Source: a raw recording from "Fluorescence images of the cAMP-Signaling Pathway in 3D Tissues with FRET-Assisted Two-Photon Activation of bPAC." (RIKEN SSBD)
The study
2pabPAC fuses the light-activated adenylyl cyclase bPAC to mTFP1, which absorbs two-photon light and passes the energy to bPAC, so cAMP production can be aimed at chosen cells in 3D tissue. PKA activity is read with the FRET sensor Booster-PKA in MDCK cysts and mouse liver.

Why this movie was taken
It is one of several control recordings of live MDCK (dog kidney) cysts with the sensor but without 2pabPAC, for comparison with cysts carrying it; some trials may reuse a cyst. Left: sensor brightness (grey). Right: smoothed acceptor/donor ratio over the baseline median, shaded by brightness, from blue (0.80) through cyan, green and yellow to red (1.35 or more); higher means more PKA activity. Channel identity is inferred. Two-photon imaging at 1040 nm; mean of 5 central planes 2 µm apart; 0.166 µm/pixel. Frames 1-5: baseline, 0-120 s, every 30 s. Frames 7-26: after local two-photon stimulation of 3 cells (per file name), 192-572 s, every 20 s. Frames 28-37: after whole-field one-photon light (blue, inferred), 623-803 s, every 20 s. Frames 6 and 27 are black and mark pauses, when light was presumably given; exact times, doses and targets are unknown. No motion or bleaching correction, so bleaching can shift the ratio slowly.

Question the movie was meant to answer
Without 2pabPAC, does the PKA sensor ratio change after either light stimulus, and if so, where and when?

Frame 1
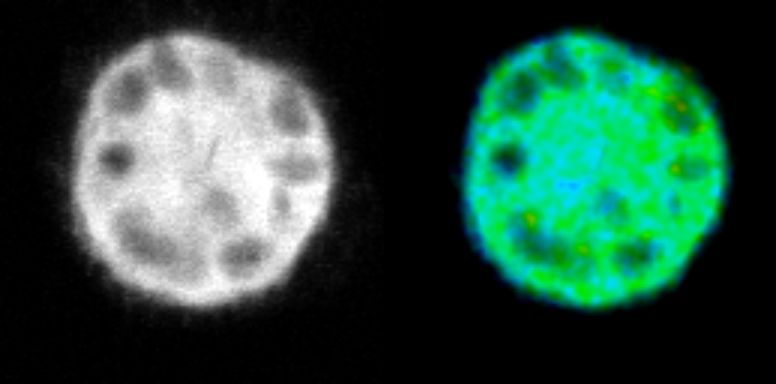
This MDCK cyst is a small ball of kidney epithelial cells, about 42 µm across, normally polarised with their basal sides outward and apical membranes facing a central lumen. Here the cells still fill the middle with bright cytoplasm. A thin dark slit near the centre is probably a narrow lumen or apical contact, so the cyst looks compact, with no wide cavity. The dark ovals, mostly around the periphery, are nuclei: the sensor stays in the cytoplasm, fitting the "NES" (nuclear export signal) in the file name.

In these cells, cAMP made by adenylyl cyclases releases PKA's catalytic subunits, which phosphorylate targets until phosphodiesterases and phosphatases reverse the signal. Booster-PKA is such a target, and its phosphorylation raises FRET. Because the cells lack 2pabPAC, neither light stimulus should drive cAMP synthesis directly. The experiment asks whether light alone still shifts the ratio, through heating, a sensor artefact or photodamage; wounded MDCK cells are known to raise cAMP in their neighbours (PMC5769656).

Before any stimulus, the cytoplasmic ratio sits close to its baseline median, with no single cell standing out as active. It is not quite even: cytoplasm on the side opposite the darkest nucleus reads about 0.03 higher than cytoplasm beside that nucleus, with the centre also low. This is a relative resting level and does not give absolute PKA activity. The fine mottling, including high and low specks over nuclei and the rim, is probably noise where sensor signal is weak.

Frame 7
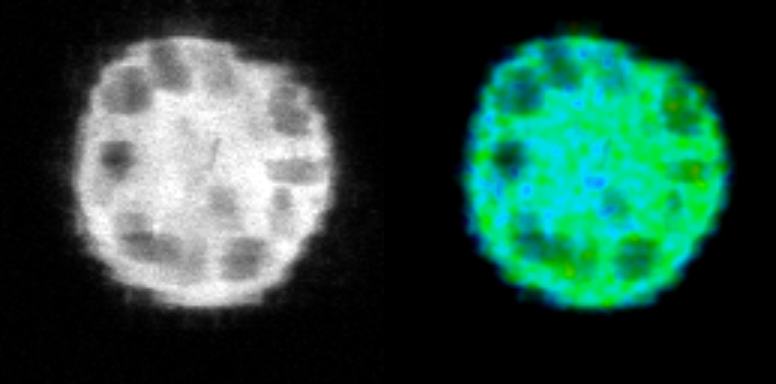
The cells show no PKA activation between baseline and the first image after the local two-photon stimulation (frame 7, about 192 s on the background's timetable rather than the labelled 134 s). No group of three cells rises above its neighbours, and no higher ratio spreads outward from any cell. The high specks over nuclei appear and vanish between baseline frames too, which supports reading them as noise.

The ratio does slip slightly, across the whole cyst rather than only in its centre. Its median goes from 0.995 to 0.985 during baseline, before any stimulus, and is 0.984 at frame 7, so the pause adds no step. A fall that starts before the light cannot be a response to it; gradual bleaching is likelier than a real fall in PKA activity.

In cysts of the same dataset that carry 2pabPAC, three separate cells are plainly raised in the first image after this pause. A response of that kind would therefore have been caught here, although a briefer one would be missed. The nuclei and central slit keep their places, so the cyst shows no gross damage. Its newly stepped outline is probably motion during the slow scan, because opposite edges tend to step as mirror images, and not blebbing.

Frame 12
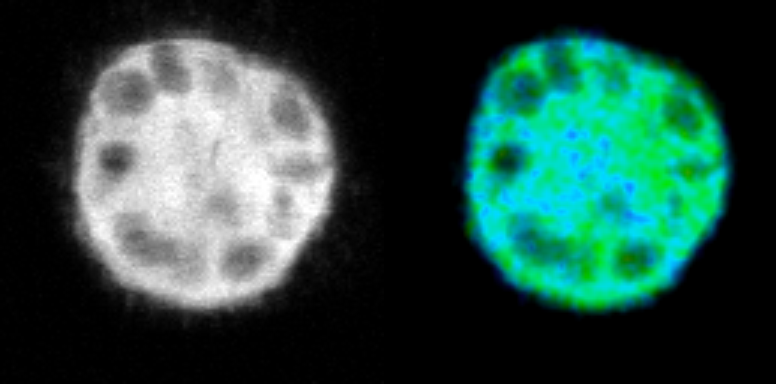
The cells still show no PKA activation in the first 100 s of imaging after the local two-photon stimulation (frames 7-12, about 192-292 s on the background's timetable). No cluster of cells climbs in ratio, and slightly higher patches near the centre and beside peripheral nuclei fade by the next frame. If light had raised cAMP in three cells, a cell-shaped rise would be expected. In 2pabPAC cysts of this dataset it is strongest in the first image and fades over a few minutes, so this is the window in which it should show. Spread to neighbours through gap junctions is possible but depends on the MDCK strain, since MDCK II cells lack the coupling (PMC9000136).

The ratio instead goes on falling slowly across the whole cyst, its median from 0.984 to 0.971, with more low specks in the middle. Cytoplasm on the side away from the darkest nucleus stays about 0.04 higher, but that difference was present in the first baseline frame, so it is not a new response. The decline continues at the baseline pace and follows no cell boundary, so bleaching is more likely than falling PKA activity.

The outline is smooth again while nuclei and central slit hold their places, supporting motion during the scan over blebbing and showing no visible photodamage.

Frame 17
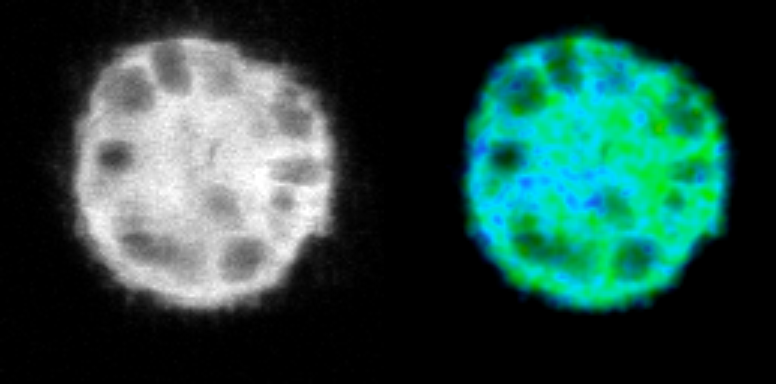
The cells still show no PKA activation up to about 200 s into imaging after the local stimulation (frames 12-17, about 292-392 s on the background's timetable). No cell or trio of cells climbs together, and the brief high specks near peripheral nuclei do not last. The ratio keeps edging down across the cyst, its median from 0.971 to 0.963. Cytoplasm toward the darkest nucleus stays about 0.045 lower than on the opposite side, no more clearly at the end than at the start. The difference grades across cells rather than following their borders, so a fixed optical gradient with slow bleaching remains likelier than local PKA inhibition.

One cell does appear to change shape: a small sensor-containing bulge, about 5 by 3 µm, appears on the outer, basal surface near the small peripheral nucleus at 312 s and persists through 357 s. Because the outline is otherwise smooth at 312 and 335 s, scan jitter alone does not explain it. It could be a bleb, a basal protrusion or material moving into focus. Its ratio is near that of the cyst, so nothing links it to PKA, and one bulge cannot establish photodamage.

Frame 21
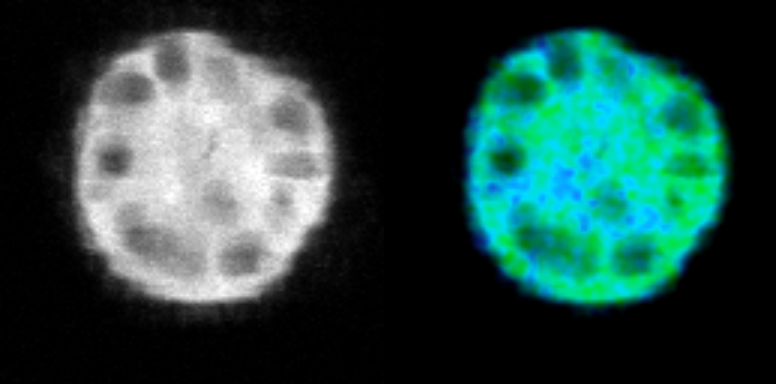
The cells still show no PKA activation after nearly five minutes of imaging following the local two-photon stimulation (frames 17-21, about 392-472 s on the background's timetable). No trio of cells rises. Patches of higher ratio around the elongated peripheral nucleus move or fade from frame to frame, as noise would.

The ratio stays on its slow, cyst-wide decline, with a median near 0.96. The central cytoplasm toward the darkest nucleus stays slightly low, and its low specks join into larger patches at 424 and 446 s. The biggest of these, about 20 µm², is no larger than one seen at 335 s that had already broken up, and it follows no cell border. It therefore does not show that phosphatases are lowering PKA phosphorylation; noise on a slowly falling ratio remains likelier.

The basal bulge noted earlier is all but gone by 379 s, so it lasted about a minute and was a transient protrusion or motion through focus rather than progressive blebbing. Nuclei and the central slit keep their arrangement, and the stepped outline at 424 s, largely gone by 446 s, is distortion from motion during the scan, so the cyst shows no sign of accumulating photodamage.

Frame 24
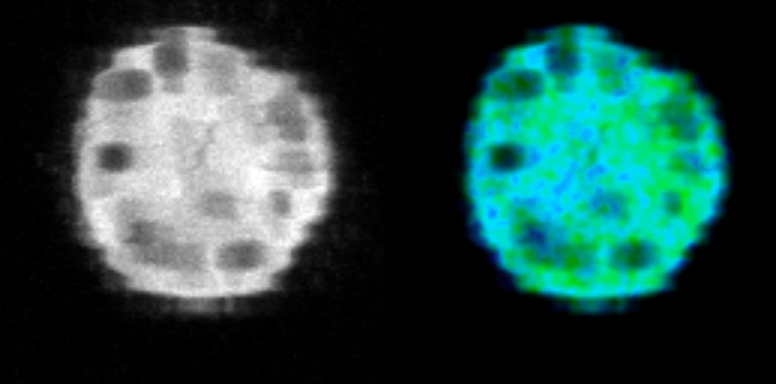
The cells show no late PKA activation through about 340 s of imaging after the local two-photon stimulation (frames 21-24, about 472-532 s on the background's timetable). No trio of cells rises, and the ratio continues its slow cyst-wide fall, the median now about 0.954, some 4% below the first frame. The larger low patch near the darkest nucleus breaks into scattered specks by 468 s and does not regroup as a cell-shaped area. That weakens any reading of it as local dephosphorylation of the sensor and favours noise on a falling background.

The cytoplasm on the side opposite the darkest nucleus stays marginally higher, by the same 0.03-0.04 as before the stimulus, so this gradient is not a late response. A slow cAMP rise in the target cells should have built up by now, though a very small one could hide in the flicker.

The nuclei and central slit keep their arrangement. The flattened nuclei and stepped edge at 513 s appear together in one frame, as scan or motion distortion would produce, so they do not show the cyst contracting or blebbing.

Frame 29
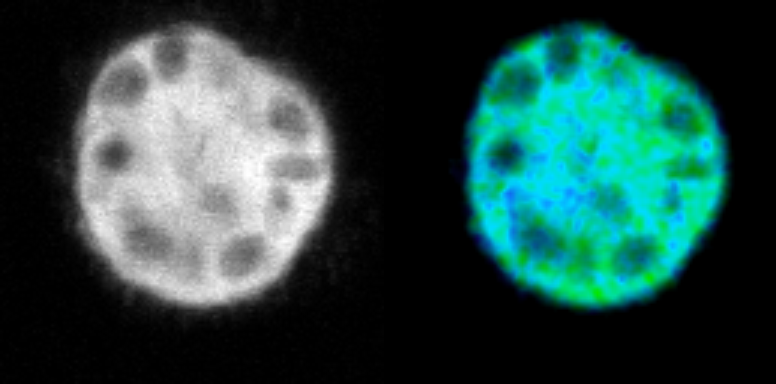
The cells show no whole-cyst PKA activation across the whole-field light pause. This interval runs from the end of post-two-photon imaging (frames 24-26, about 532-572 s on the background's timetable) to the first two images after the whole-field light (frames 28-29, about 623-643 s). If that light raised cAMP in every cell, the ratio should climb across the whole cyst, and in two 2pabPAC cysts of this dataset it is already about 0.2 higher in the first images after the pause. Here the median reads 0.954, 0.947 and 0.948 before the pause, and 0.955 and 0.952 after it. That is a pause in the slow decline, or a rise of well under 0.01. Two control cysts show a similar tiny step, so it is more likely an effect of interrupted imaging or of the light on the sensor than PKA activation. Two images cannot exclude a slow rise still to come, or a brief one that reversed during the pause.

Low specks regroup between the darkest nucleus and the centre at 558 s, before the pause, and thin out by 625 s, so they are neither a light response nor lasting sensor dephosphorylation.

The nuclei and slit keep their places. A shallow flattening of the basal surface predates the pause and hardly changes across it; this may be minor movement or focus drift, and is not evidence of photodamage.

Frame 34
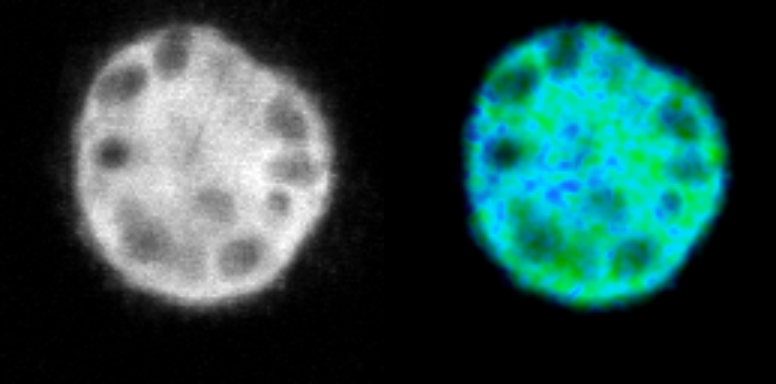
The cells still show no PKA activation about two minutes into imaging after the whole-field light (frames 29-34, about 643-743 s on the background's timetable). This weakens the possibility, left open earlier, of a slow rise still to come. Light-driven cAMP production throughout the cyst should raise the ratio in most cells together, yet their cytoplasm resumes its slow fall, the median going from 0.952 to 0.946. Slightly higher spots near the peripheral nuclei opposite the darkest one shift between frames without filling a cell.

Low specks merge between the darkest nucleus and the centre at 714 s, then break into smaller patches by 736 s. The same region did this before the whole-field light, so noise on a slowly falling background, perhaps from bleaching or focus drift, remains likelier than dephosphorylation of the sensor.

The shallow basal indentation deepens and eases without progressing, while the nuclei and the thin central slit keep their arrangement. The cyst therefore shows no visible collapse or sustained blebbing, although subtler photodamage would not show here.

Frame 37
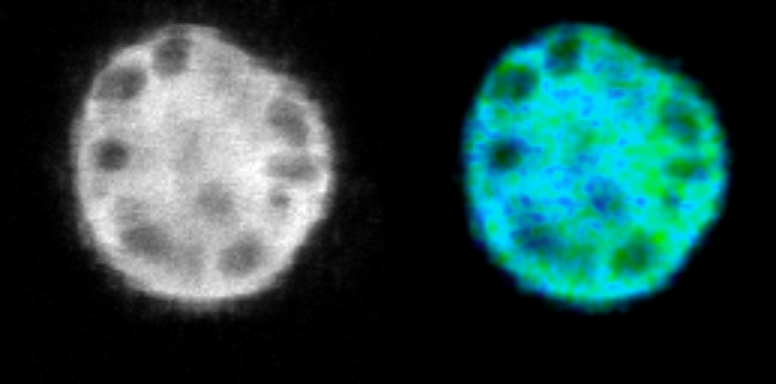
The cells end the recording with no sign of PKA activation, three minutes into imaging after the whole-field light (frames 34-37, about 743-803 s). No cell, trio or whole-cyst rise appears; the median ratio ends near 0.94, about 5% below its start after a slow, cyst-wide decline. Low specks lie over the interior nucleus at 758 and 803 s but are much weaker at 736 and 781 s. They flicker where sensor is sparse, so they do not show PKA activity changing in that nucleus. The slightly higher ratio opposite the darkest nucleus persists without growing.

In this cyst, then, neither light stimulus visibly raised PKA activity without 2pabPAC. The likeliest reason is that the cells have no photoactivated cyclase to make extra cAMP. The result also argues against a large, lasting sensor artefact from light. The movie cannot exclude brief responses during the pauses or changes below the flicker, and it includes no cAMP stimulus showing that this cyst's sensor can respond.

The nuclei and shallow basal indentation remain in place. The central slit, still a thin line at 736 s, weakens and blurs into a dim patch by 803 s, more likely through movement out of the imaged planes than lumen closure. The stepped edge at 758 s eases in the following frames and again suggests motion during the scan rather than cell damage.

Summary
Light does not visibly activate PKA in this MDCK cyst, whose cells carry Booster-PKA but lack 2pabPAC. The sensor reports the balance between phosphorylation by cAMP-released PKA and removal by phosphatases. At baseline (0-120 s, background timetable), no cell stands out as active, although cytoplasm opposite the darkest nucleus reads 0.03-0.04 above cytoplasm beside it, a difference that persists throughout. No trio rises after local two-photon stimulation (192-572 s), and the cyst as a whole does not rise after whole-field light (623-803 s).

The ratio drifts down across the whole cyst, its median from 0.995 to 0.94. The fall starts during baseline, runs at about 0.007-0.008 per 100 s in each imaging run, and parallels a loss of sensor brightness. Bleaching is the likeliest cause, perhaps with focus drift, but a modest fall in PKA activity remains possible. The nuclei largely keep their arrangement. A basal bulge comes and goes within about a minute (312-357 s labels), one stretch of the basal surface flattens by about 1 µm before the whole-field light, and the central slit blurs only in the last frames.

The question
Largely answered for this cyst. Neither stimulus produces a visible ratio increase, either in single cells or across the cyst: compare frames 1-5 with 7-26 and 28-37. No step follows the first pause (0.985 before, 0.984 after). After the second the median is only 0.003 higher (frames 28-30 against 24-26), and two other control cysts show steps of 0.005-0.006. By contrast, in two 2pabPAC cysts of this dataset three separate cells stand out, by roughly 0.1-0.25, just after the local stimulation, and the whole cyst rises by about 0.2 after whole-field light, so responses of that kind would have been obvious here. The slow fall began before either stimulus and follows no group of cells. A local rise below about 0.03 could hide in noise and drift, brief responses during the black frames (6 and 27) would be missed, the target cells are unknown, and without a cAMP stimulus this cyst's own sensor is untested. One cyst cannot establish the general result, although two other controls also show no clear response.

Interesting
1. The ratio falls by a similar 0.04-0.05 in the centre and on all sides. One sister control drifts down at a similar pace, whereas another drifts slightly up, so the drift varies between cysts. Faster acceptor than donor bleaching is a likely cause here; slow loss of basal PKA activity is a low-confidence alternative. Test with unstimulated cysts at several laser powers, a phosphorylation-dead sensor, then forskolin to check responsiveness.

2. The central slit is a distinct line to about 743 s (frame 34), fainter at 783 s and only a dim patch at 803 s, while the basal surface between two peripheral nuclei had already flattened. The cyst may be remodelling a narrow lumen and its surface, but movement through the averaged planes is more plausible, because a pale nucleus beside the flattened surface also fades gradually. Confidence is low. Test with full z-stacks, an apical marker and a membrane label, with and without light.

3. One nucleus sits well inside the cyst and no wide lumen is seen, whereas two other control cysts show a clear central cavity. The cyst may be immature or multilayered; I am moderately confident of the position, less of its meaning, because an off-centre section could mimic it. Test with whole-cyst stacks stained for podocalyxin, ZO-1 and nuclei.

